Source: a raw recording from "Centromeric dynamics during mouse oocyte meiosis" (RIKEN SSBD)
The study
The collection holds confocal time-lapses of mouse oocytes in meiosis, made to follow SUMO, PIAS ligases, Sgo2 and PP2A at centromeres, and centromeric cohesion. This is one of several CENP-C recordings of Sgo2-/- and Sgo2+/+ oocytes.

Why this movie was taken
It records one Sgo2-/- oocyte expressing mNeonGreen-CENP-C. Left panel: fluorescence, with mNeonGreen-CENP-C in green (targets kinetochores) and H2B-mCherry in magenta (chromosomes), as a maximum projection of 21 planes 1.2 µm apart, so depth is lost and objects can overlap. Right panel: transmitted light, middle plane only. Field 30 µm, 0.068 µm per pixel. 360 frames about 1.81 min apart, 0 to 648.9 min; time zero is the first frame, and the meiotic stage then is not recorded. No added treatment is mentioned. Ten frames are missing and black. Jumps of the whole field are probably the microscope re-centring. Images are smoothed, gamma 0.8, with fixed contrast per channel; bleaching is uncorrected, so slow dimming may not be biological.
Question the movie was meant to answer (inferred from the record): without Sgo2, how do the chromosomes and their CENP-C signals move and change in arrangement over time during oocyte meiosis?

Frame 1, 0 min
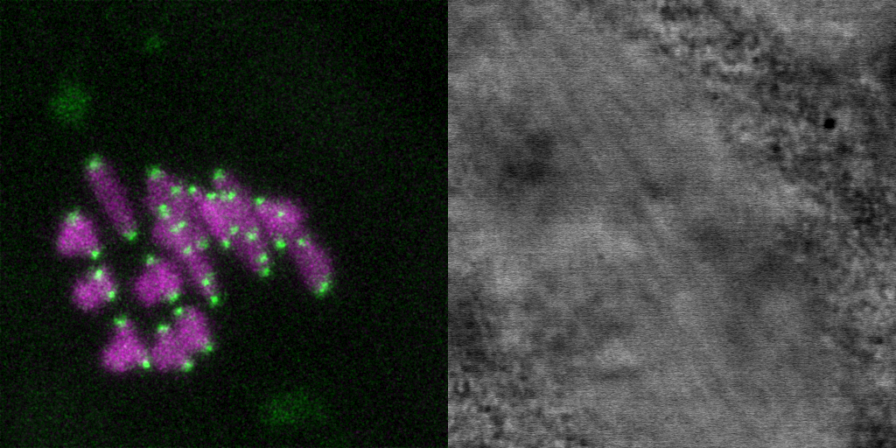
The oocyte is in meiosis I, probably late prometaphase or metaphase I, with homologous chromosomes still joined as bivalents. Mouse chromosomes are telocentric, so a bioriented bivalent carries sister-kinetochore pairs at its two ends: CENP-C marks both tips of several elongated H2B bodies, one about 5.5 µm long. Most lie roughly parallel, as expected when microtubules pull homologs toward opposite poles while chiasmata and arm cohesion resist. The rounder bodies, also with CENP-C at opposite edges, are probably shorter bivalents, some seen obliquely. The set forms a broad, uneven band rather than a tight plate, although projection may exaggerate its depth. Fine striations in an organelle-poor zone flanked by granular cytoplasm fit a spindle along the bivalents' axis. Two diffuse CENP-C-channel patches, roughly 25 µm apart on either side of the chromosomes, may mark its poles.

Normally, separase cleaves Rec8 cohesin along the arms at anaphase I, separating homologs, while Sgo2 recruits PP2A to keep centromeric Rec8 dephosphorylated and protected. Sisters thus stay paired until anaphase II. Sgo2 loss should not by itself dissolve cohesion before separase acts, consistent with these intact bivalents. The test is whether paired CENP-C signals part prematurely after anaphase I, and whether chromosome alignment or stretching is altered earlier.

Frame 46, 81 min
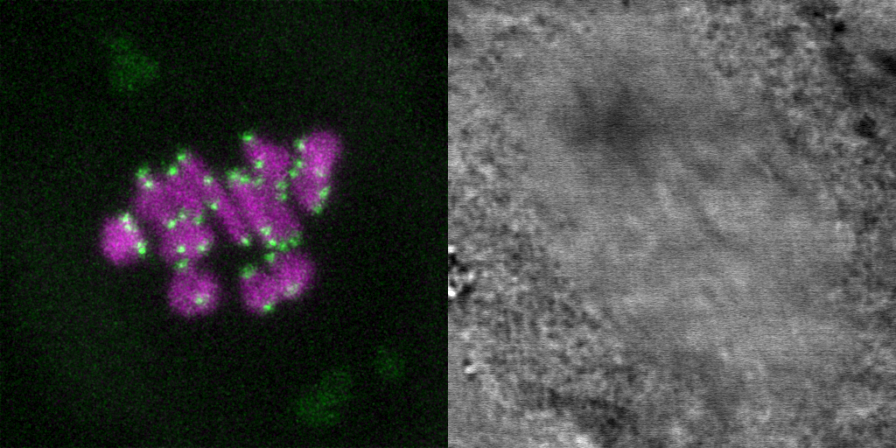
The oocyte remains in meiosis I, and its bivalents come into a more compact band around the spindle equator without separating. Along the spindle axis the set narrows from roughly 16 to 12-13 µm by 54 min, mainly as outlying bivalents join the group, then stays near that depth. The putative pole patches lie 25-28 µm apart and are furthest apart around 54-72 min, so the spindle is not shortening; but a spindle coming to lie flatter would also make the band look thinner, and its share cannot be separated from real congression.

Neighbouring bivalents continually change places, as expected if kinetochore microtubules keep adjusting while the spindle turns slightly. CENP-C still marks opposite ends of recognisable bivalents, including a narrow one about 5 µm long, so homologs remain joined and under probable bipolar tension. Two rounded bivalents at one edge of the band come to overlap between 27 and 40 min, giving doublets on each side; these therefore do not show sister separation. At most, congression without Sgo2 is progressing, and the cohesin-protection test still awaits anaphase I.

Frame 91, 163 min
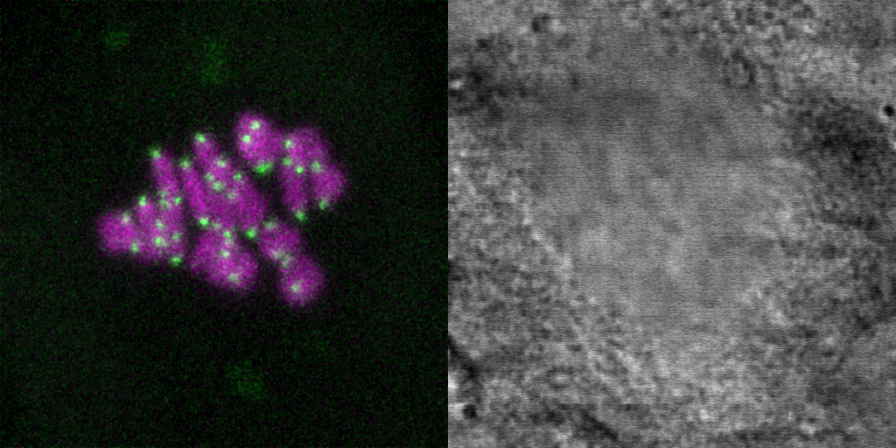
The oocyte is still in metaphase I-like alignment, and the chromosome set shows no further compaction. It spans about 13 µm along the spindle axis, much as before, and remains ragged, although a tilted plate seen obliquely would look deep and ragged too. One bivalent bulges toward one pole at 108 min, led by a CENP-C focus, and by 136 min that side is more even; rounded bivalents persist on the opposite edge. This fits kinetochore microtubules still adjusting pull on each homolog, and gives no sign of anaphase; whether the oocyte is delayed cannot be judged without knowing its stage at the start.

The spindle turns roughly 20°, and narrow bivalents swing with the line between the putative poles, so they are probably held by it. Several remain about 4 µm between end CENP-C foci, indicating intact arm cohesion. Shorter pole spacing at 163 min (about 22 µm) may be tilt.

One rounded bivalent shows two CENP-C foci about 1 µm apart near one end; these could be resolved sister kinetochores or overlap. Cohesin protection remains untested.

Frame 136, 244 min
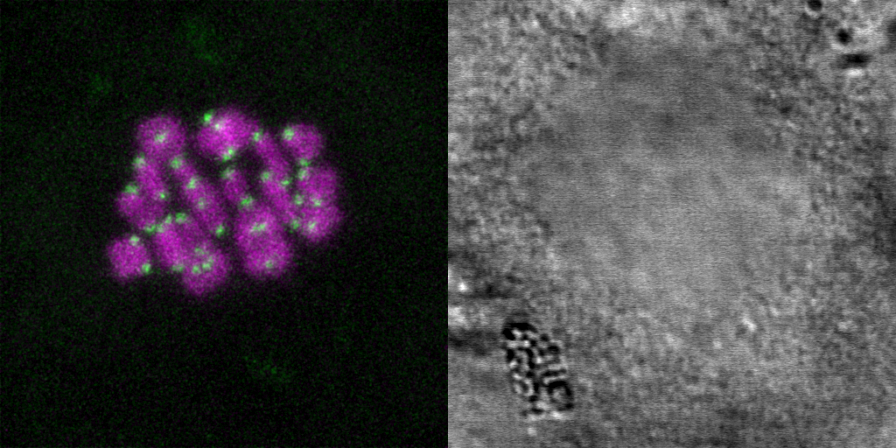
The oocyte holds its bivalents in metaphase I while the spindle probably tips relative to the imaging plane and then partly back. Around 202 min the bivalents spread apart in projection, narrow ones shorten to roughly 2-3 µm between end CENP-C foci, and both putative pole patches fade from view. By 231-244 min both patches are visible again, about 21-23 µm apart, and the narrow bivalents look longer and slanted with their axis. Foreshortening explains all of this better than loss of kinetochore tension or homolog separation.

The spread view resolves many separate bodies, most with CENP-C at opposite ends, with broad bivalents mostly around the periphery and narrow ones inside. Homologs therefore remain joined.

The close foci on one rounded bivalent at 163 min look like a single focus by 177 min, so they probably reflected orientation or overlap, or brief resolution of sisters, rather than lasting separation. Without Sgo2, cohesion still appears intact before separase acts.

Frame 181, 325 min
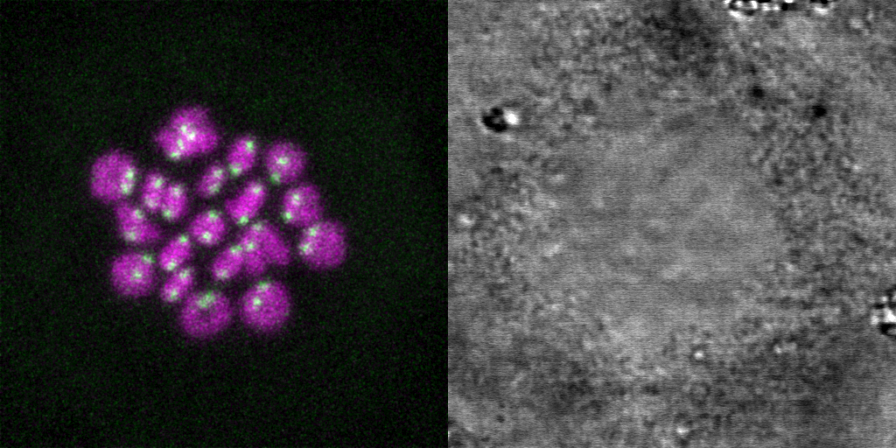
The oocyte remains in metaphase I while its spindle swings about 45° in the imaging plane between 271 and 311 min, then probably tips toward the viewing axis. Narrow bivalents turn with the line between the putative poles, which stay about 22-25 µm apart, so the chromosomes move with the spindle; rolling of the whole oocyte could contribute.

At 325 min both pole patches are out of view and narrow bivalents show end CENP-C foci only about 1-2 µm apart, as around 202 min. This near end-on view resolves roughly 19-20 bodies, close to the 20 bivalents expected in mouse, most with several CENP-C foci, rather than two separated chromosome groups. Homologs therefore remain joined; the close foci cannot be read as split sisters. Broad bivalents mostly ring the narrow ones, showing that arrangement persists.

From about 257 to 311 min one polar region shows two patches, probably separate acentriolar MTOC clusters at a broad pole, if these patches mark MTOCs.

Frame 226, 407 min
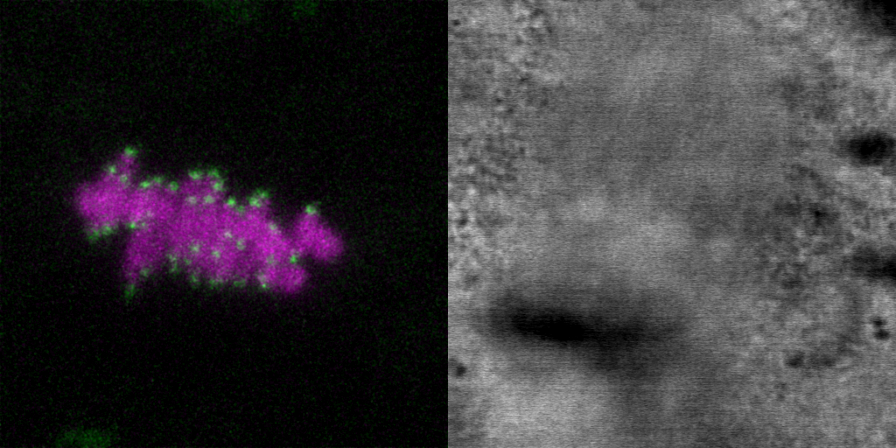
The oocyte holds all its homologs joined in metaphase I while the spindle stays almost end-on until about 365 min, then tips back side-on by 394-407 min. End-on, about 20 bodies lie in a disc roughly 17 µm across. Broad peripheral bivalents carry CENP-C on their inward sides, so their kinetochores probably engage the spindle while arm chromatin bulges outward.

As the spindle lies down, the close foci part into opposite ends of elongated bivalents by 380 min, confirming foreshortening. At 407 min CENP-C lines both faces of a plate about 18 µm wide but only 6-7 µm thick, with no gap in H2B. Homologs are therefore bioriented and well aligned by this time, even without Sgo2.

The putative poles are now at least 30 µm apart, from a flatter spindle, elongation or both. In other work Sgo2 loss slows biorientation and keeps the spindle checkpoint active, delaying APC/C activation by about 2 h (PMC3816256). That could lie behind this long hold, but the unknown starting stage prevents timing it here.

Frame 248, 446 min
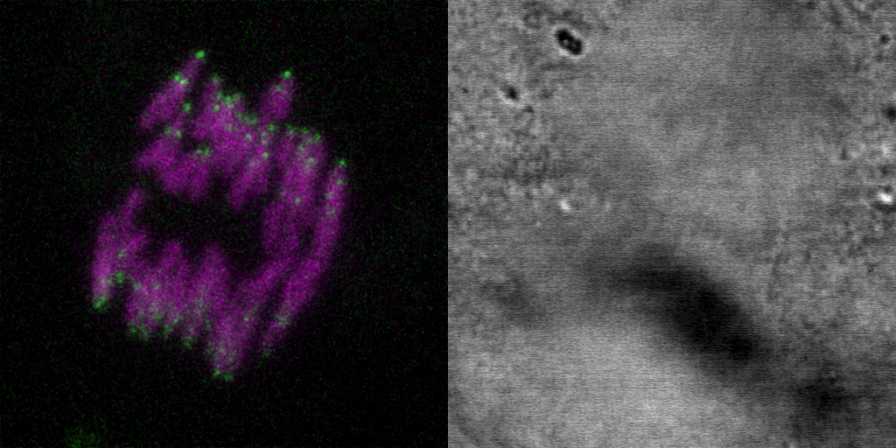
The oocyte has entered anaphase I: arm cohesion gives way and homologs are being pulled toward opposite poles. Its bivalents still form one continuous plate at 441 min, which thickens slightly by 443 min and is splitting by 445 min. The CENP-C fronts go from about 6 to 7, then 11, then 16 µm apart at 446 min, a combined rate near 2.5 µm/min. Such abrupt, near-synchronous release fits APC/C activation freeing separase to cleave arm Rec8.

CENP-C leads at the outer tips and chromatid arms trail as parallel, slender strands, so kinetochore pulling drives the movement. A clear gap divides part of the set, but at one side chromatin still spans about 14 µm between opposing CENP-C tips, probably homologs just losing distal contact, or overlapping. The bivalent end that jutted poleward from about 425 min did not prevent anaphase.

Homolog separation evidently proceeds without Sgo2. Unprotected centromeric Rec8 may now be cleaved too, but crowded foci do not yet show whether sisters part.

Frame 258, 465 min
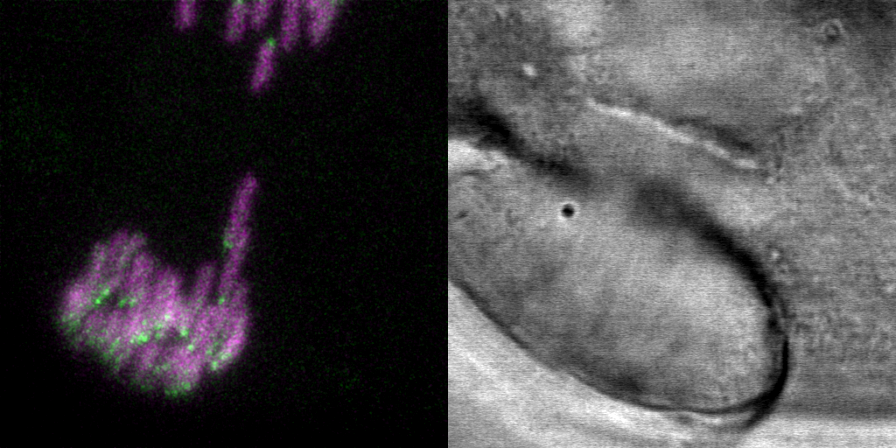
The oocyte completes homolog separation in late anaphase I and extrudes the first polar body. The main CENP-C fronts move from about 16 to 25 µm apart by 455 min, so separation slows to roughly 1 µm/min after its fast start.

The sets spread into many slender rods at staggered positions, most with one CENP-C focus at the leading tip. The better-resolved set shows about 35 foci at 448-452 min, well above 20 dyads, and more than the 20-28 resolved in a wild-type set at a similar stage, where foci often pair at the tip of broad, two-armed bodies. Sister chromatids are therefore probably already parting without Sgo2, although dyads also carry two kinetochores each, so this is not proof.

One homolog pair parts last: its arms still meet end to end at 455 min, are clear by 459 min, and lie about 5-6 µm apart by 465 min. Its CENP-C foci separate at only about half the bulk rate, so weaker pull or late release of distal arm cohesion is likely. The polar-body laggard is one slender rod with one focus; a second rod lies alongside with its own focus about 3 µm ahead, more like separate chromatids than one dyad.

By 448-450 min a smooth membrane rounds up around the chromosome set nearest the cell surface, dividing it from granular ooplasm, while the other set moves largely out of view by 465 min. A cytokinetic furrow is probably closing between the laggards.

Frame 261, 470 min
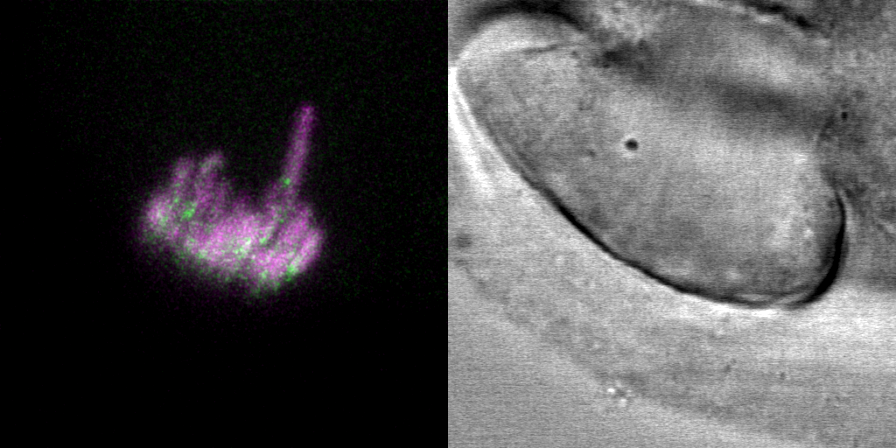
The polar-body chromosomes are gathering into a tighter group as the lagging chromosome is drawn in, while the polar body itself flattens out against the perivitelline space. The laggard's CENP-C focus moves from roughly 10 to 7.5 µm behind the leading CENP-C front, and steadily closes on the nearest focus ahead of it. Its trailing arm stays about 5 µm long, so tilt alone is a poor explanation; continued poleward pull at its kinetochore probably brings it in late. Segregation therefore seems delayed rather than failed.

The oocyte's retained set leaves the field by 468 min, largely because the view shifts to follow the polar body, so the two sets can no longer be compared. A smooth cortex outlines the polar body, but its egg-side border remains blurred, so complete abscission cannot be claimed.

The laggard still shows one resolved focus, and the focus it closes on belongs to a separate slender rod beside it, about 3 µm ahead at 466 min. Two rods with terminal foci so far apart fit separated chromatids better than one dyad, though they need not be sisters. CENP-C in the main set is too crowded and blurred to show how many sisters have lost cohesion without Sgo2.

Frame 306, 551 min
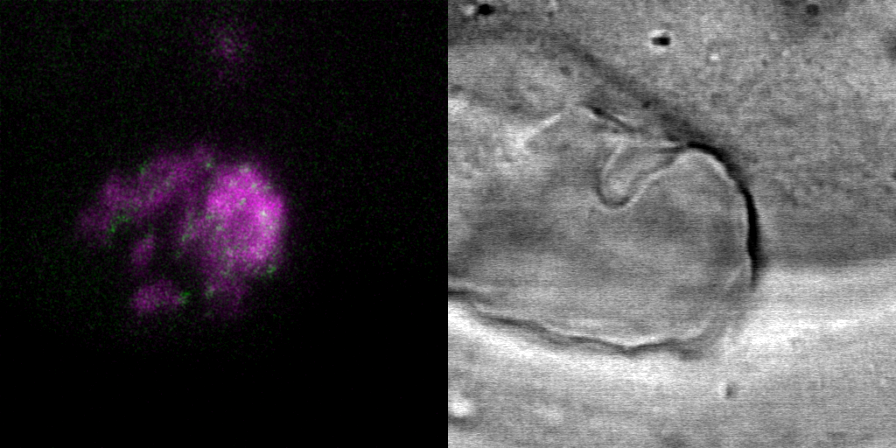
The polar body's chromosomes finish gathering, then lose their individual outlines. At 475 min two parallel slender rods still protrude where the laggard lay; by 479 min both are drawn in and the set forms one cluster dotted with CENP-C foci, supporting delayed rather than failed segregation, though tilt may hide the arms.

From 510 min part of the cluster smooths and brightens in H2B, forming a rounded mass about 6-7 µm across by 551 min, while several clumps remain outside. The H2B peak only returns to about its level before 490 min, so overlap or a shift in depth could explain this as well as chromatin coalescence or degeneration. CENP-C foci lose nearly half their brightness, much faster than in meiosis I, so bleaching alone is a poor explanation; chromosomes leaving the imaged depth or kinetochore loss are likelier.

Between 510 and 539 min, two CENP-C foci about 1.5 µm apart lie between two outlying H2B bodies. They could be sister centromeres parting without Sgo2-protected cohesion, or neighbouring chromosomes, so cohesin protection stays unresolved.

The egg-side membrane folds and becomes clearer, suggesting a more complete division. A faint H2B patch inside the ooplasm at 551 min may be the oocyte's retained set, too dim to interpret.

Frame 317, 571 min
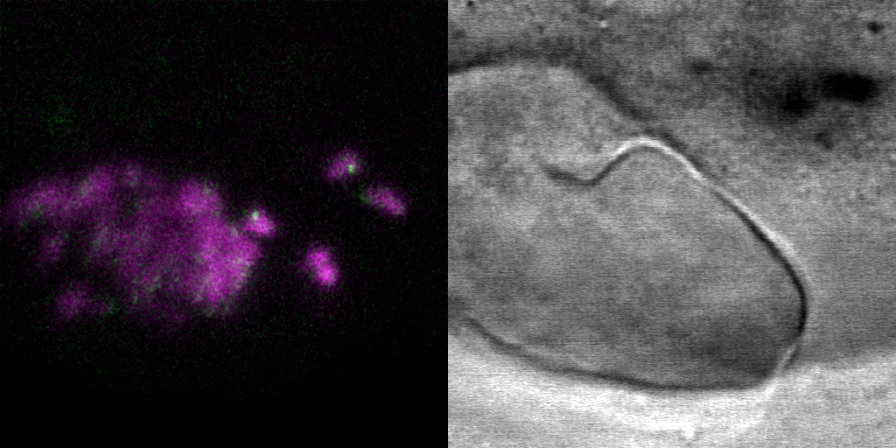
The oocyte's retained chromosomes probably begin to come into view, and they look like separate compact bodies rather than a gathered metaphase II plate. Faint H2B bodies appear beyond the polar-body mass at 559-560 min, and by 571 min four are distinct, each about 2-3 µm long. Two lie over granular ooplasm outside the polar-body border; the others project near or across that border, so their owner is less certain. Their abrupt appearance as polar-body chromatin dims fits a change in imaged depth better than new condensation, and the polar body's rounded mass turns clumpier and more elongated at the same time.

By 571 min three carry a single resolved CENP-C focus near an edge or tip, and two neighbours have foci about 2 µm apart. Single chromatids would look like this, as found in spreads of other Sgo2-deficient oocytes at metaphase II (PMC3816256), but sister pairs with merged foci would too, and most of the set is unseen. This is suggestive, not proof, of lost cohesion.

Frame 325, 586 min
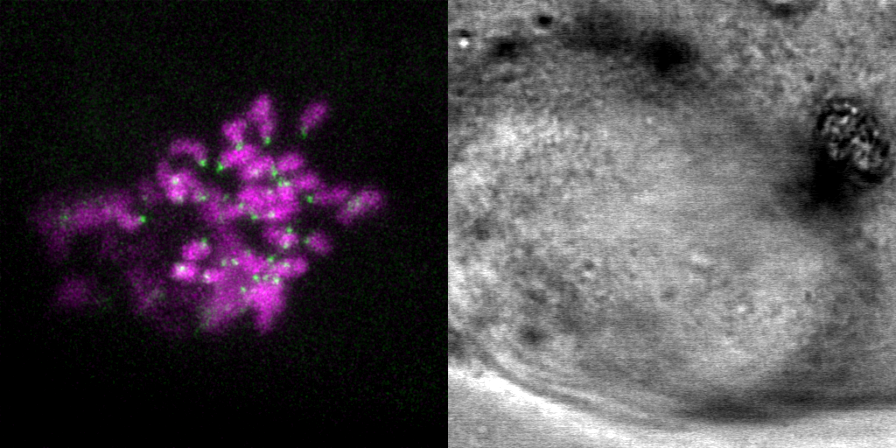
The oocyte's retained chromosomes now come into view about 140 min after anaphase I, as a loose scatter roughly 15 µm across rather than a tight metaphase II plate. They appear through a change in imaged depth: granular ooplasm replaces the smooth polar body by 584-586 min, while bodies dip out and return between 577 and 580 min. The sharp bodies noted at 568-571 min, including those near the border, therefore probably belong to this set.

Many H2B bodies are short rods, 2-3 µm long, and the isolated ones mostly carry one CENP-C focus at one end, as a telocentric single chromatid would. I count at least 25, more than the 20 dyads expected, although overlap and polar-body chromatin could inflate this. Premature sister separation is now likely, consistent with unprotected Rec8 being cleaved at anaphase I. Single chromatids cannot biorient, which would explain the scatter; a tilted or still-congressing set could contribute. Some close foci may still be paired sisters.

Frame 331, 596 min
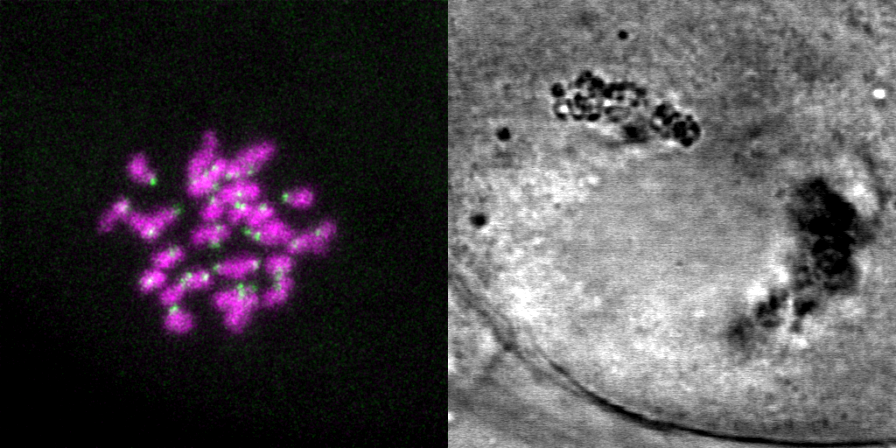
The oocyte's retained chromosomes stay scattered without forming a metaphase II plate, and they now look mostly like single chromatids. The diffuse polar-body chromatin drops out of the imaged volume by about 589 min, yet roughly 25-30 H2B bodies remain inside an organelle-poor, probably spindle-occupied zone. Polar-body material therefore did not account for the excess over 20 dyads, although overlap keeps the count approximate.

Two isolated peripheral rods each keep one CENP-C focus at one end for about 9-10 min while their orientation shifts. Bioriented sisters would more likely resolve as a close pair, so this strengthens the case that centromeric cohesion was lost without Sgo2. Some bodies still carry two foci and could be dyads or overlapping neighbours.

Many outer rods point CENP-C inward and their arms outward, probably because kinetochore microtubules hold them while arms are pushed away. Outliers draw in and the set narrows slightly, to about 16 by 13 µm; changing tilt could contribute.

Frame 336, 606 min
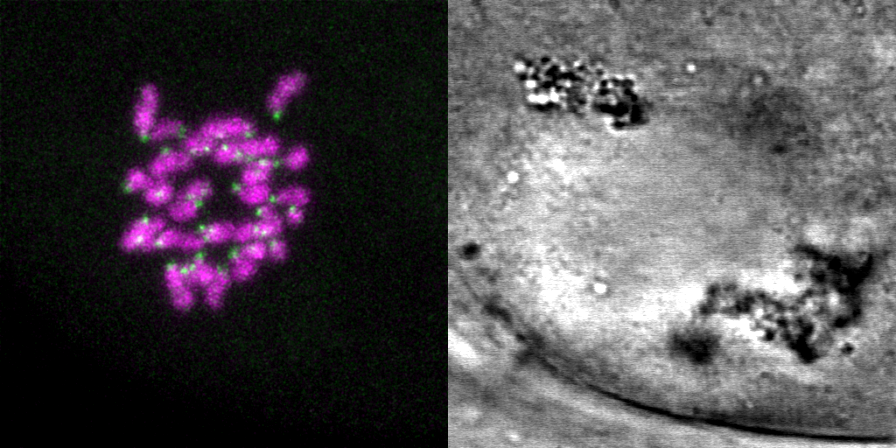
The oocyte's retained chromosomes keep rearranging without forming a metaphase II plate, as expected for single chromatids that lack a sister to provide opposing tension. Outliers at two flanks draw in, narrowing the set from about 16 to 13 µm, while two rods about 3.5 µm long come to project beyond another edge by 606 min. The inward drift noted earlier is therefore not steady congression, and spindle tilt or rolling may contribute.

Both projecting rods carry their resolved CENP-C at the inward end with the arm outward. Another isolated rod holds this arrangement throughout, supporting kinetochore attachment while spindle forces push arms away, and again showing no split sister pair.

By 606 min many chromosomes surround a sparse centre containing one close pair. A microtubule bundle seen end-on could keep such a centre clear, but chance overlap in projection could give the same picture, and no spindle fibres are resolved. I still count roughly 30 bodies, which favours lost centromeric cohesion without Sgo2, although that pair and other close neighbours could be surviving dyads.

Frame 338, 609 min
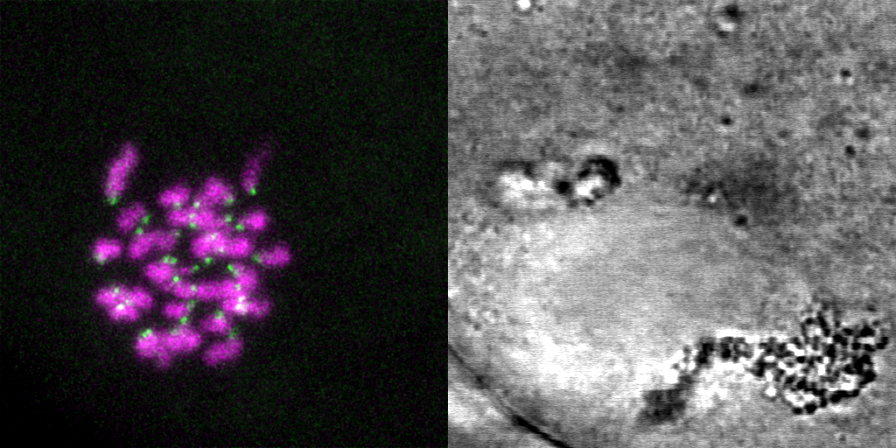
The oocyte's retained chromosomes shuffle locally without congressing: their main set stays about 13 µm across. The sparse centre narrows by 607 min and is crowded with H2B bodies and CENP-C foci by 609 min, as central bodies shift within about 3 min. The ring-like arrangement was therefore brief, so a microtubule bundle or end-on spindle holding the centre clear is not needed to explain it.

The two projecting rods keep one resolved CENP-C focus at the inward end, and their arms lengthen in projection, one from about 3.4 to 4 µm as it swings. This fits a kinetochore held by microtubules while the arm pivots, though changing tilt could do the same. The other arm turns thin and faint by 609 min while its CENP-C stays bright, so the arm is probably leaving the imaged depth.

Neither rod shows a split sister pair, adding modest support for single chromatids without Sgo2. Foci about 0.5 µm apart elsewhere could still be dyads or neighbours.

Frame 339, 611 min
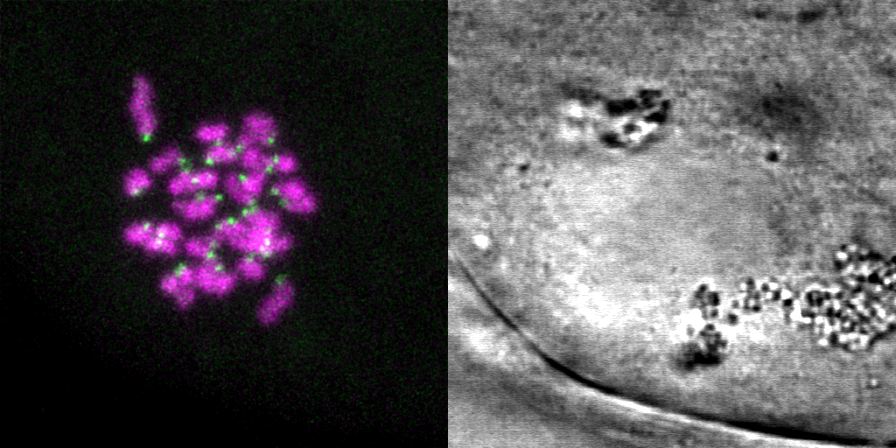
The oocyte's retained chromosomes still show no metaphase II plate. Their main set stays about 13 µm across while single rods move at its edges, as expected if chromatids lack sister-generated opposing tension.

Allowing for a shift of the whole field, one peripheral rod swings and moves out by roughly 2 µm in under 2 min, with its resolved CENP-C still on the inner end. This is too local to be a shift of the set; arm-directed ejection or a change in kinetochore pull is likely, though tilting may add to the apparent movement. The persistent long rod swings about 25° around its single CENP-C end, again fitting kinetochore anchorage with a freely pivoting arm.

The fading rod, including its CENP-C, is no longer identifiable; it probably left the imaged depth or overlapped the set. A flank body now shows two foci about 1 µm apart, which could be a dyad or two overlapping chromatids, so the reading of widespread but not universal sister separation stands.

